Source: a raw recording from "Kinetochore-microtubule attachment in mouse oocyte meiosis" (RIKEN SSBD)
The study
The authors ask how the stability of attachments between kinetochores and microtubules is controlled during meiosis I in mouse oocytes, looking at Aurora B/C kinases and the phosphatase PP2A.

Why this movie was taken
It is one of a set of recordings of oocytes expressing different PP2A regulatory subunits (B55, B56 or PR72), each fused to three mEGFPs; the set appears meant to compare where they are found. This one is B55 (by the folder name). No drug or other treatment is recorded. Left panel: confocal fluorescence, a maximum projection of 17 planes 1.5 µm apart; green is the B55 fusion, magenta is H2B-mCherry (chromosomes). Right panel: transmitted light, middle plane only. 55 frames, about 15 min apart, 0 to 809.3 min; 0.068 µm per pixel, field about 30 µm. The stage at the first frame is not recorded. Four frames are missing and black. Whole-field jumps are probably microscope re-centring. Images are smoothed, gamma 0.8, with fixed contrast per channel, so a weak channel may show mostly background; bleaching is uncorrected. The projection hides depth. This recording was not chosen for what it shows.

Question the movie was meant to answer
Where is the B55 fusion relative to the chromosomes over time, and does this change?

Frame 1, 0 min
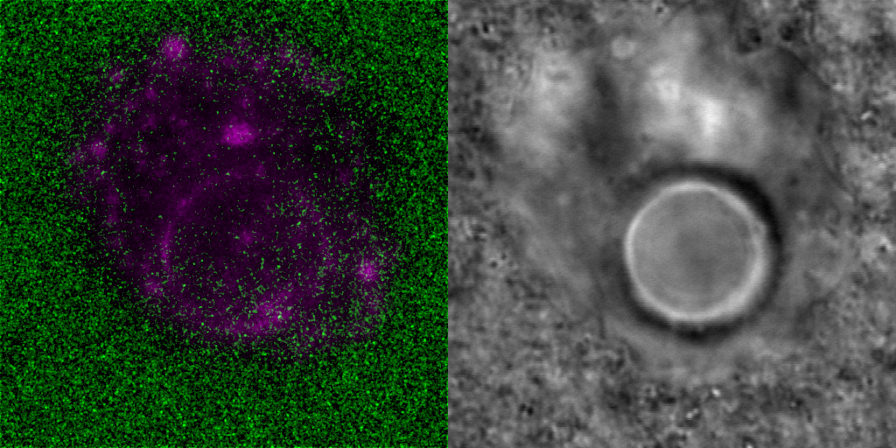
This is a mouse oocyte still arrested in prophase I. An intact nucleus, the germinal vesicle, roughly 20 µm across, holds the duplicated, paired homologous chromosomes and one large, smooth nucleolus, and granular cytoplasm surrounds it. H2B-mCherry marks diffuse chromatin with several denser clumps, probably heterochromatin, some at the nuclear edge, plus a faint partial rim around the nucleolus. Nothing has condensed into separate chromosomes, so there is no sign of meiotic resumption yet.

When meiosis resumes, Cdk1 activation normally breaks down the nuclear envelope, a spindle assembles, and kinetochores capture microtubules. Aurora B/C destabilises those attachments by phosphorylating kinetochore proteins, and PP2A can oppose it. PP2A's regulatory subunit helps decide where the phosphatase acts, so the experiment asks whether B55 gathers at chromosomes or stays elsewhere.

At present the B55 fusion is mainly cytoplasmic: its grainy signal fills the cytoplasm and drops sharply over the nucleus, with no enrichment on the chromatin. The triple-mEGFP fusion is probably too large to diffuse freely through nuclear pores, though active export or cytoplasmic binding could also exclude it. The signal is close to noise, so autofluorescence may contribute and weak nuclear or kinetochore pools could be missed.

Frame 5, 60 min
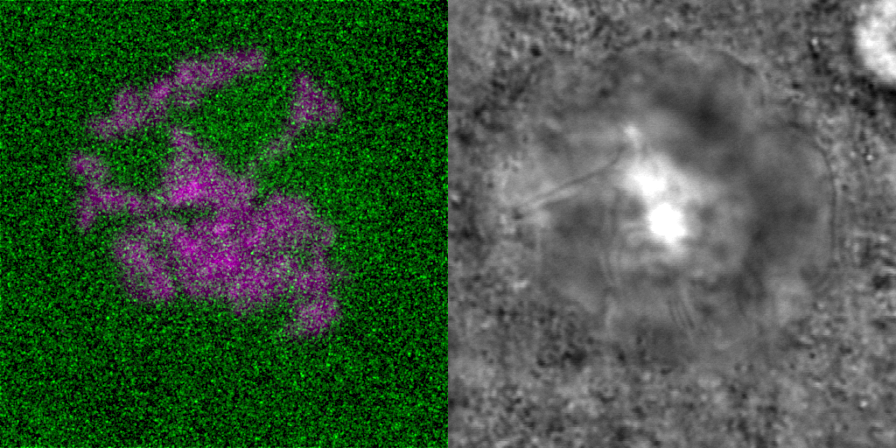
The oocyte has left prophase arrest: its germinal vesicle broke down between 45 and 60 min. Chromatin condensation came first. By 45 min the H2B-mCherry signal had strengthened and drawn in around the nucleolus, while B55 was still kept out of the nucleus. By 60 min the smooth nucleolus is gone, fine folds cross the old nuclear area, probably collapsing envelope, and the chromatin forms thick clumps and strands, not yet resolvable as separate bivalents. Rising Cdk1 activity probably drives all three, by phosphorylating lamins, pore proteins, condensins and nucleolar components.

The B55 fusion has flooded the former nuclear space and is about a fifth brighter there, between the chromatin masses, than in the cytoplasm outside, while it dips over the chromatin itself. This fits loss of the nuclear barrier rather than recruitment. The area still looks free of granules in transmitted light, so the excess is probably soluble protein in a volume that holds few organelles, not organelle autofluorescence. Firm cytoplasmic anchoring now seems less likely; size exclusion and active export both remain possible. No spindle shape is evident yet.

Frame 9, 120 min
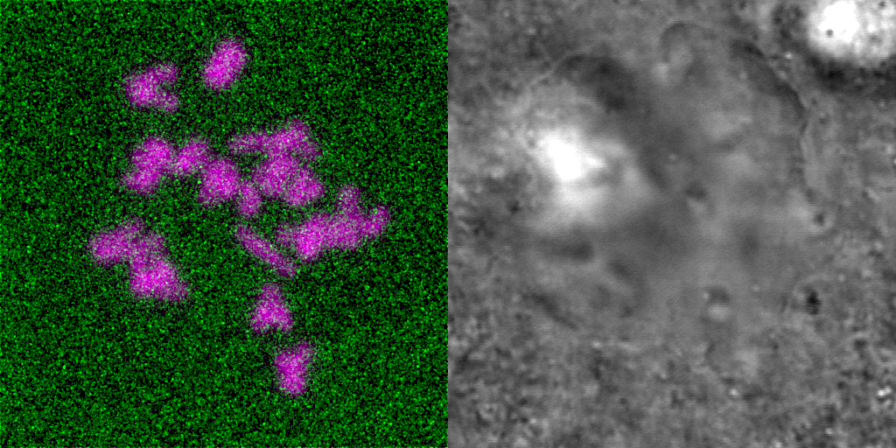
The oocyte is resolving its chromatin into individual bivalents, the paired homologues that the meiosis I spindle must align. Most compaction came by 75 min, when the broad H2B-mCherry strands had tightened into separate, brighter clumps. By 105 to 120 min these have become compact bodies, some rod-like, others V-shaped or lobed, as expected for homologues linked by chiasmata. Condensins probably drive this shortening. Fewer than the 20 bivalents of a mouse can be counted because several overlap in projection.

The bodies are also somewhat more spread out than at 75 min and form no plate. In other mouse oocytes, early spindle microtubules push bivalents outward before they align, so this may be early prometaphase; no spindle is visible to confirm it. The granule-free zone persists, its edge still marked by thin folds, probably envelope remnants.

The B55 fusion stays diffuse, with no spots or halo on the newly separated bivalents, so any kinetochore pool is absent or too weak to detect.

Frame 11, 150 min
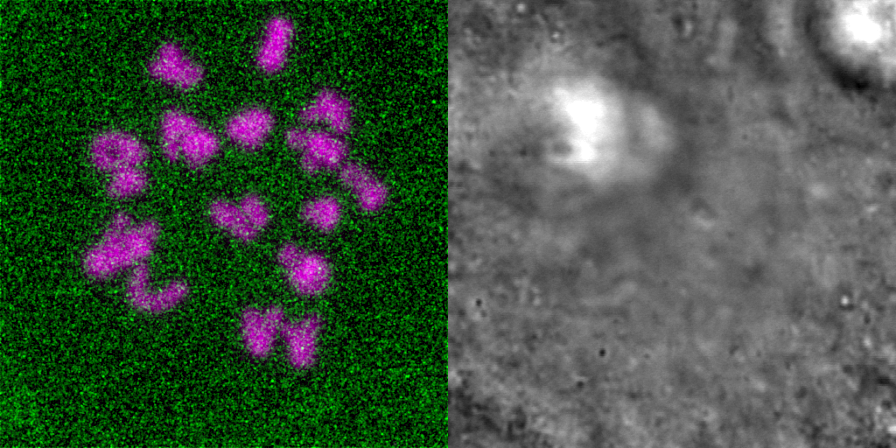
The oocyte is separating its bivalents from one another as they keep compacting. The central cluster has broken up: by 135 min a chromatin-free gap had opened inside the group, and by 150 min most bodies stand apart around a sparsely occupied middle. The group still spans about 20 by 24 µm, so the inner bivalents have been redistributed rather than the whole set expanding. The thin central rod is no longer seen as such, and most bodies are now short and lobed, though a few still overlap.

In other mouse oocytes, a growing ball of microtubules pushes bivalents to its surface, where they form a belt before aligning. This pattern probably reflects that early prometaphase step, but the spindle is unlabelled and projection could hide bivalents above or below the gap. No plate has formed. The envelope folds are lost from the imaged plane by 150 min, through dispersal or a focus shift.

The B55 fusion stays diffuse, filling the gaps without visible spots on the better-separated bivalents.

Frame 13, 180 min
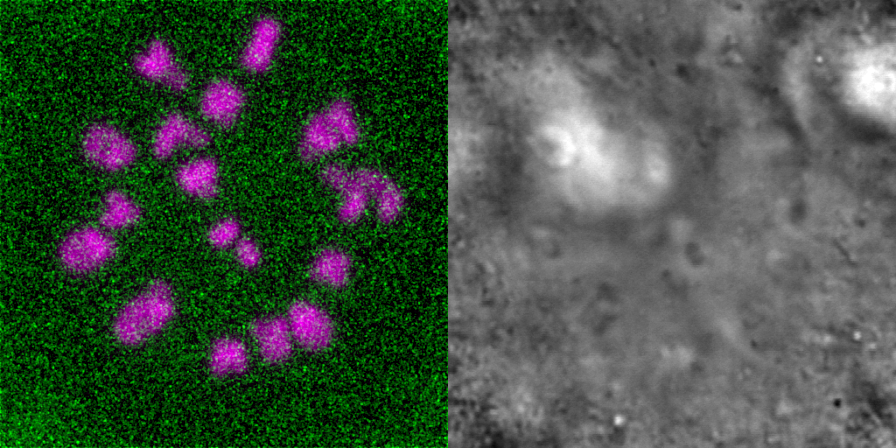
The bivalents are spreading outward into a looser ring, still without a plate. The set widened from about 20 to 23 µm across while its length stayed near 24 µm, so the central gap is now broader. Microtubules from a growing spindle probably push them outward, as in early prometaphase of other mouse oocytes, although rotation of the group could also widen the projection.

The bivalents also continue to shorten or turn: the long, U-shaped chromatin at the ring's edge is replaced by two lobes at 165 min and a compact oval by 180 min, though overlap may contribute. A V-shaped body left in the middle has become two small masses, nearly separate by 180 min. These may be homologues held by a thin chiasma and pulled apart by microtubules, but the bivalent may simply have tilted, and isolated stretching does not indicate anaphase.

The B55 fusion remains diffuse through the widening gap, with no paired spots on this or other bivalents.

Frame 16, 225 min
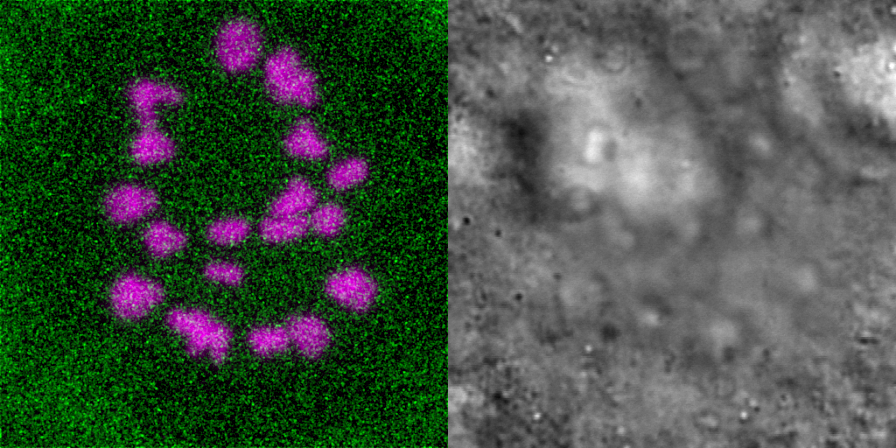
The bivalents are still rearranging in prometaphase, now drawing in along one axis. The group first reached about 25 µm wide at 195 min, then narrowed to about 20 µm by 210 min and 19 µm by 225 min, while its length stayed near 24 µm. Several inner bivalents have moved toward the margin, leaving one large chromatin-free area bordered by bivalents, with a row crossing the middle. Microtubules probably drive this, perhaps as the spindle begins to organise an axis, but a tilting belt of bivalents would also look narrower in projection. There is still no plate.

The two small central masses moved from about 2 to 3 µm apart between 195 and 210 min, then held that distance. A stretched bivalent with a faint link remains possible, but the clear gap now also suits unpaired homologues or two unrelated bodies.

The B55 fusion still shows no chromosomal spots. Its signal is somewhat stronger in the surrounding granular cytoplasm, where autofluorescence may contribute.

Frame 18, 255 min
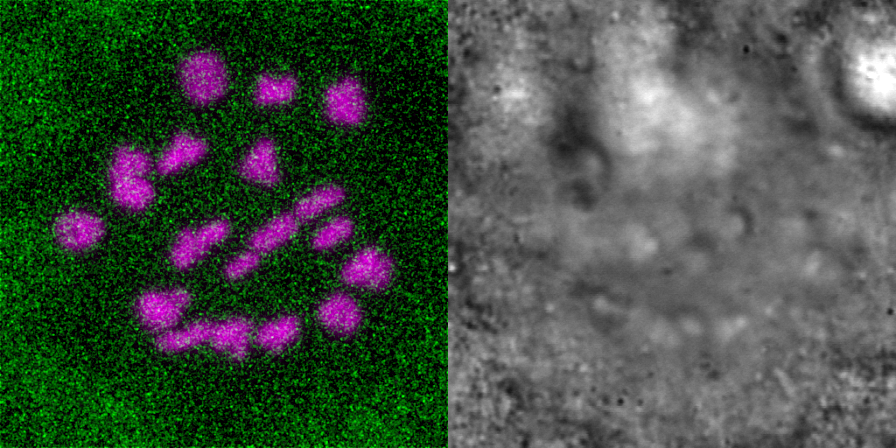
The bivalents are still in prometaphase, and several in the interior now share an orientation. By 255 min about five elongated bodies lie nearly parallel, some end to end, whereas most at the edge look rounder. Microtubules are probably starting to pull these bivalents along a common spindle axis. Stretch from opposite poles would produce rods like these, but a tilt of the group could also turn their long sides into view, and chromosome shape alone cannot show that attachments are correct or stable.

The narrowing reported at 225 min has reversed: the group widened from about 19 to 23 µm while its length fell from about 24 to 21 µm. Reorientation or continued rearrangement therefore now seems likelier than steady gathering along one axis. Bivalents also re-entered the large gap, and no plate has formed. The two small masses were still about 3 µm apart at 240 min, but cannot be followed confidently to 255 min.

The B55 fusion stays diffuse, without spots at the ends of the elongated bivalents.

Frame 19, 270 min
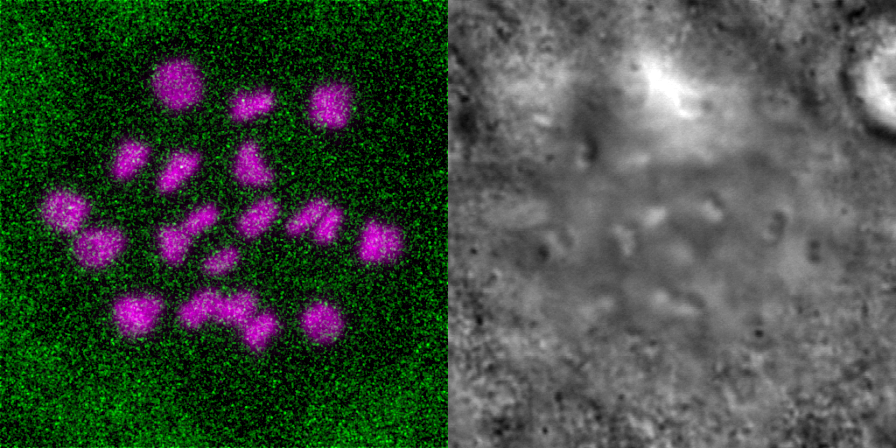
The bivalents are still being repositioned one by one in prometaphase, and about 20 bodies can now be counted, the number expected for a mouse oocyte, although touching pairs leave some uncertainty. This makes early loss of homologue pairing less likely, and the two small masses followed earlier were probably separate bivalents. Likewise, a two-lobed body at the edge gave way to two compact bodies about 6 µm apart, most simply two overlapping bivalents moving apart rather than homologues separating.

Six or so interior bivalents keep a similar slant, so their shared orientation was not momentary and pull along a common spindle axis becomes more plausible. Their end-to-end row has broken up, however, and most edge bivalents still look round, perhaps seen end-on. The group now spans about 25 by 20 µm, with no plate.

The B55 fusion stays diffuse and weaker here than in the surrounding cytoplasm. Isolated bright points occur both on and off chromatin, as expected from noise.

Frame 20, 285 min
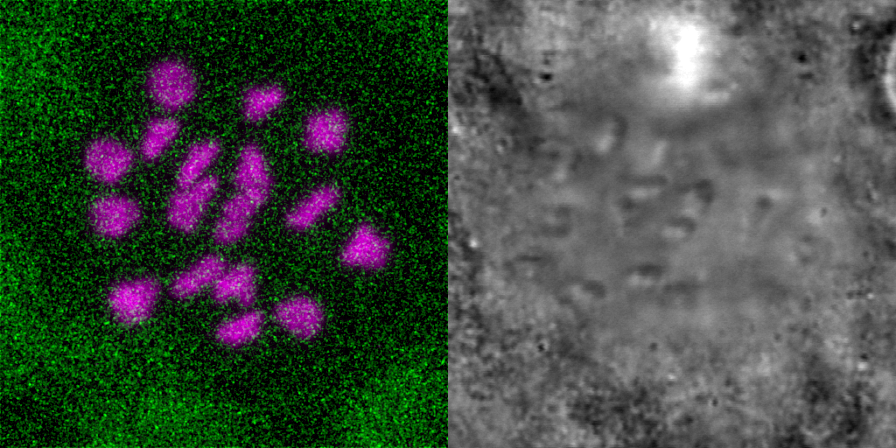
The bivalents remain in prometaphase, with the inner ones regrouping and no plate forming. The two at one flank shifted inward by up to roughly 4 µm, and the group narrowed from about 25 to 20 µm while its other dimension held near 20 µm. Similar narrowing has reversed before, so I would not call this congression.

The inner bivalents now lie closer together as two overlapping, end-to-end pairs, and a chromatin-free band separates them from the group below. Most of these rods still share a slant, which strengthens the case for microtubules acting along a common axis, though an unlabelled spindle cannot confirm it. Edge bivalents mostly stay round. Only about 17 separate bodies can be counted; new overlap in projection is the likely reason, not chromosome loss.

The B55 fusion forms no spots on bivalents, including at rod ends, and stays weaker among them than in the granular cytoplasm. Partial displacement of cytoplasm by a spindle, or autofluorescence outside it, could explain the difference.

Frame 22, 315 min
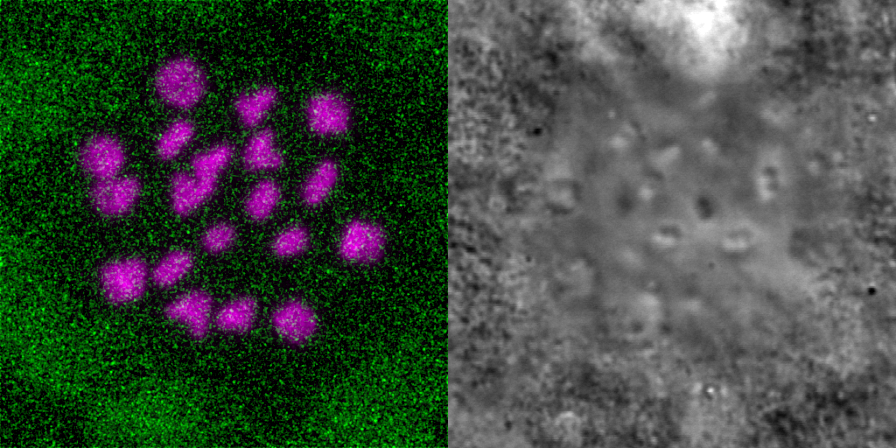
The bivalents remain in prometaphase, with inner ones still moving along their shared slant. By 300 min, one rod at the inner flank had lengthened from about 4.4 to 6 µm, and the neighbouring end-to-end pair was also drawn out. By 315 min the rod's place is taken by two short bodies about 4.5 µm apart and the pair's by three, so two small bodies now lie in the formerly empty band.

This could mean homologues separating early, but about 19 or 20 bodies are now countable, matching 20 intact bivalents, so overlapping bivalents sliding apart is simpler. It also supports overlap as the reason for the low count at 285 min. Microtubules probably drive the movement along their common axis, although turning of the group could also uncover hidden bivalents. The group still spans about 21 by 20 µm, with no plate.

The B55 fusion stays diffuse and weaker among the bivalents, with no spots marking the parted ends.

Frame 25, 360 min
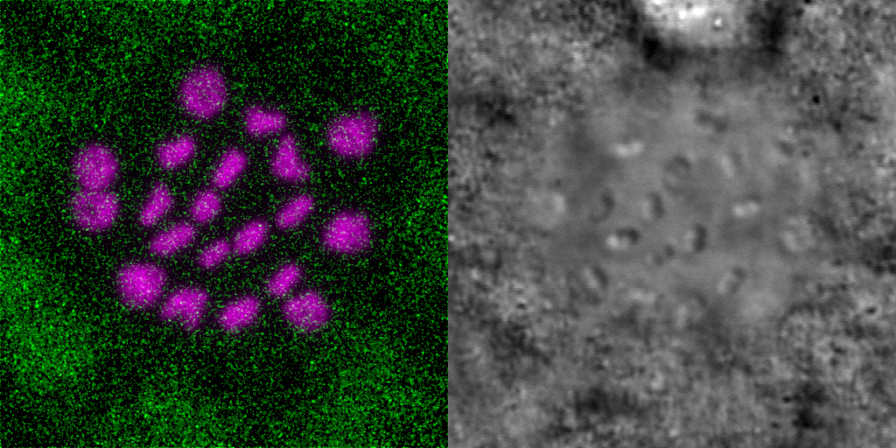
The oocyte has now spread its bivalents into an even, almost single-layered array: 20 bodies can be counted at 360 min, with little overlap, so the earlier low counts were overlap and no homologues have visibly parted. The large round bivalents stay around the edge, where they average about 6.5 µm² in projection, and the smaller ones, about 3.8 µm², sit inside. The inner clump at 315 min resolved by 330 min into separate bodies. Two inner pairs touched at 345 min and were apart again by 360 min, while most neighbour positions held over that last step, so movement may be slowing.

My repeated "no plate" assumed a side view; this disc, about 20 by 18 µm, could instead be a belt or plate seen roughly along the spindle axis. Many inner bivalents are sharp together in the middle transmitted-light plane, which supports a flat array. The slant many rods share remains unexplained, and without spindle or depth, alignment is unproven.

The B55 fusion shows no chromosomal spots, but its level among the bivalents has kept falling, from about 60% of that in the surrounding cytoplasm at 285 min to less than half now. H2B-mCherry stays almost steady, so dimmer imaging alone is an unlikely cause; displacement by the spindle or loss of a soluble pool, with autofluorescence remaining outside, would fit.

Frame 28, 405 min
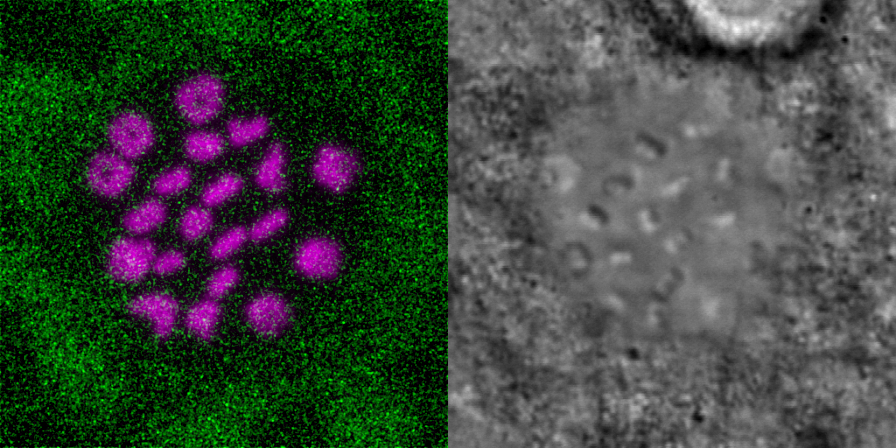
The oocyte is holding its 20 bivalents in one coherent array that turns largely as a unit, which favours a prometaphase belt or metaphase I plate seen roughly along the spindle axis. From 375 to 390 min most of the set turned about 20° clockwise, with extra shifts on one flank, then eased back only a few degrees by 405 min; the inner rods' shared slant turned with the clockwise step. That slant is therefore a property of the array, not proof of poleward pull in the image plane as I suggested earlier. A large vesicle outside the array shifted the same way, so the whole oocyte may be turning.

The array also rounded from about 21 to 18.5 µm across as two edge bivalents moved inward. Several round edge bivalents now show paler centres, as expected for ring bivalents with two chiasmata seen from a pole. No homologues have separated.

The B55 fusion still forms no chromosomal spots and remains weaker in the granule-free zone.

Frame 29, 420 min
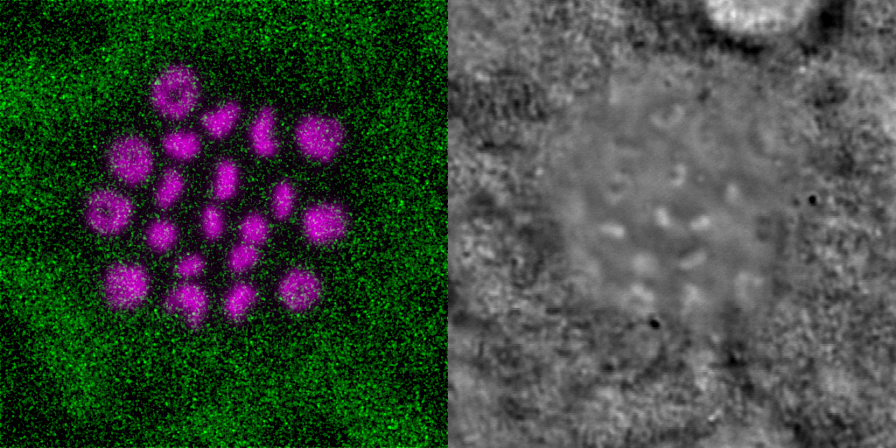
The bivalents are still held as one array, which has turned back by roughly 15 to 20° counterclockwise, cancelling the earlier clockwise turn. Nearly all neighbours kept their order. The large vesicle outside did not follow that turn, so the array, probably with its spindle, more likely rotated within the cytoplasm than with the whole oocyte; one vesicle is weak evidence, as it may move independently.

Several inner bivalents turned further, by about 40 to 50°, while others barely changed. This corrects my claim that their slant belongs simply to the array: individual bivalents can also swivel, or tilt in depth. Spinning around the spindle axis while kinetochores stay attached would fit a belt or plate seen from a pole, but the spindle remains unlabelled.

All 20 bivalents are countable and the array still spans about 18 µm, so there is no anaphase. Two edge bivalents show clearer pale centres, supporting ring shapes. The B55 fusion remains diffuse, without chromosomal spots.

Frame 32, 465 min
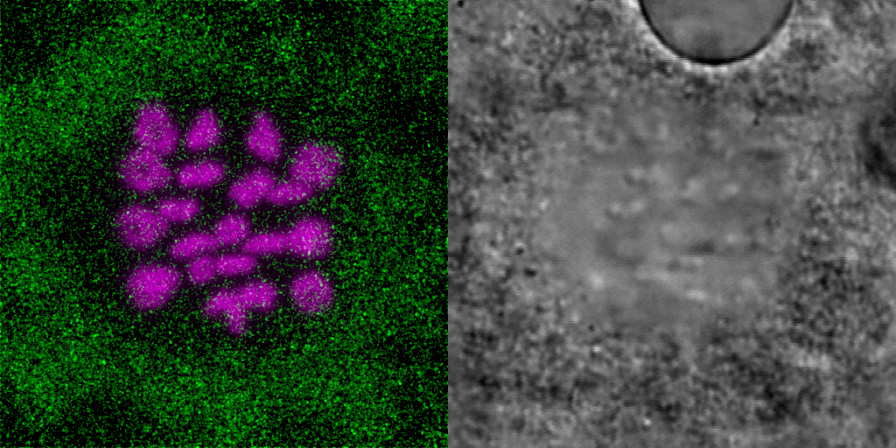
The oocyte is drawing its bivalents closer together while the inner ones take on a new common orientation. The array shrank from about 18 µm across to 16 µm by 450 min and roughly 15.5 µm by 465 min. It narrowed in both directions, so simple tilting is not enough and microtubules are probably gathering the bivalents, in late prometaphase or metaphase I.

Most inner rods, nearly upright at 420 min, lie close to horizontal by 450 min and look slightly longer by 465 min, when the pale ring centres at the edge have also faded. The edge bivalents largely kept their order, so the array did not turn as a disc. A spindle tipping away from a polar view would bring stretched bivalents into side view like this. That now seems likelier than the spinning I suggested at 420 min, though individual swivelling remains possible.

About 20 bodies are still countable, so no homologues have visibly separated. The B55 fusion shows no chromosomal spots and stays weaker in the granule-free zone.

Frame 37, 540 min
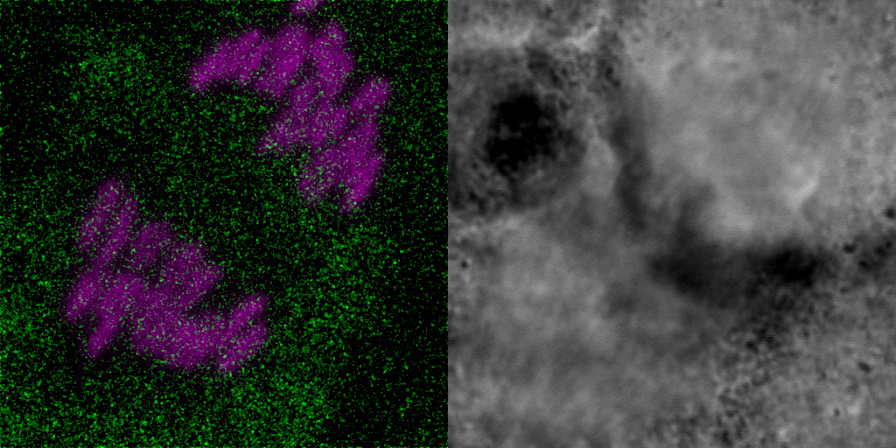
The oocyte has entered anaphase I: between 525 and 540 min its homologues parted into two chromosome sets with centres about 16 µm apart, roughly 8 h after nuclear envelope breakdown. Beforehand, bivalents lengthened into parallel oblique rods between 480 and 510 min, matching faint streaks in the granule-free zone that are probably spindle fibres. The sets separated along that same slant, supporting the reorientation into side view inferred at 465 min. APC/C and separase, which cleaves arm cohesin, normally trigger this step.

One bivalent, already apart from the rest at 495 min, had moved to about 8 µm from the equator toward one pole by 510 min, and it stayed short while the others stretched, so it may have lacked tension from both poles. It is not distinct at 525 min, when the group had tightened to about 12 µm along the axis; it may have rejoined or be overlapped. No laggard is visible between the sets, though one set reaches the field edge. A new dark boundary now curves between them, probably the polar body furrow.

The B55 fusion shows no clear enrichment on either set or between them. H2B-mCherry and B55 have both dimmed since 465 min, probably as the spindle moved out of good imaging depth, so weak recruitment at anaphase onset could be missed.

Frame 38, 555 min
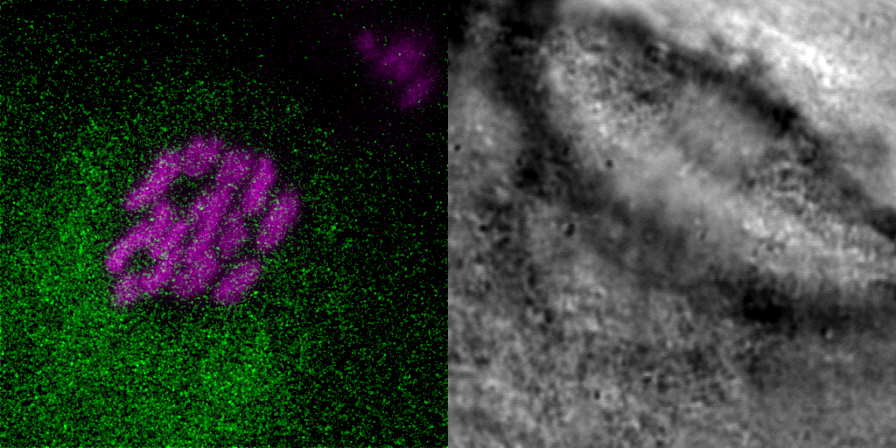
The oocyte appears to be in late anaphase or telophase I, with one chromosome set staying beside B55-rich cytoplasm and the other now 17 µm away, probably entering the first polar body. The retained set has changed from a band about 16 µm long to a broader array of about 13 by 11 µm, with compact rods distinguishable. Tilting of the division axis probably exposes more of its face. The distant set is small and dim, so it may be clumping, or lying partly outside the imaged depth. The retained chromosomes show no decondensation, as expected in mouse oocytes, which pass into meiosis II without an interphase.

Two dark boundaries now enclose a lens-shaped region, but the distant set projects beyond it. My furrow assignment at 540 min is therefore less certain, and completed cytokinesis cannot be claimed.

The B55 fusion stays diffuse, with no spots on retained chromosomes. It is nearly absent around the distant set, where depth or space outside the cell could explain the loss.

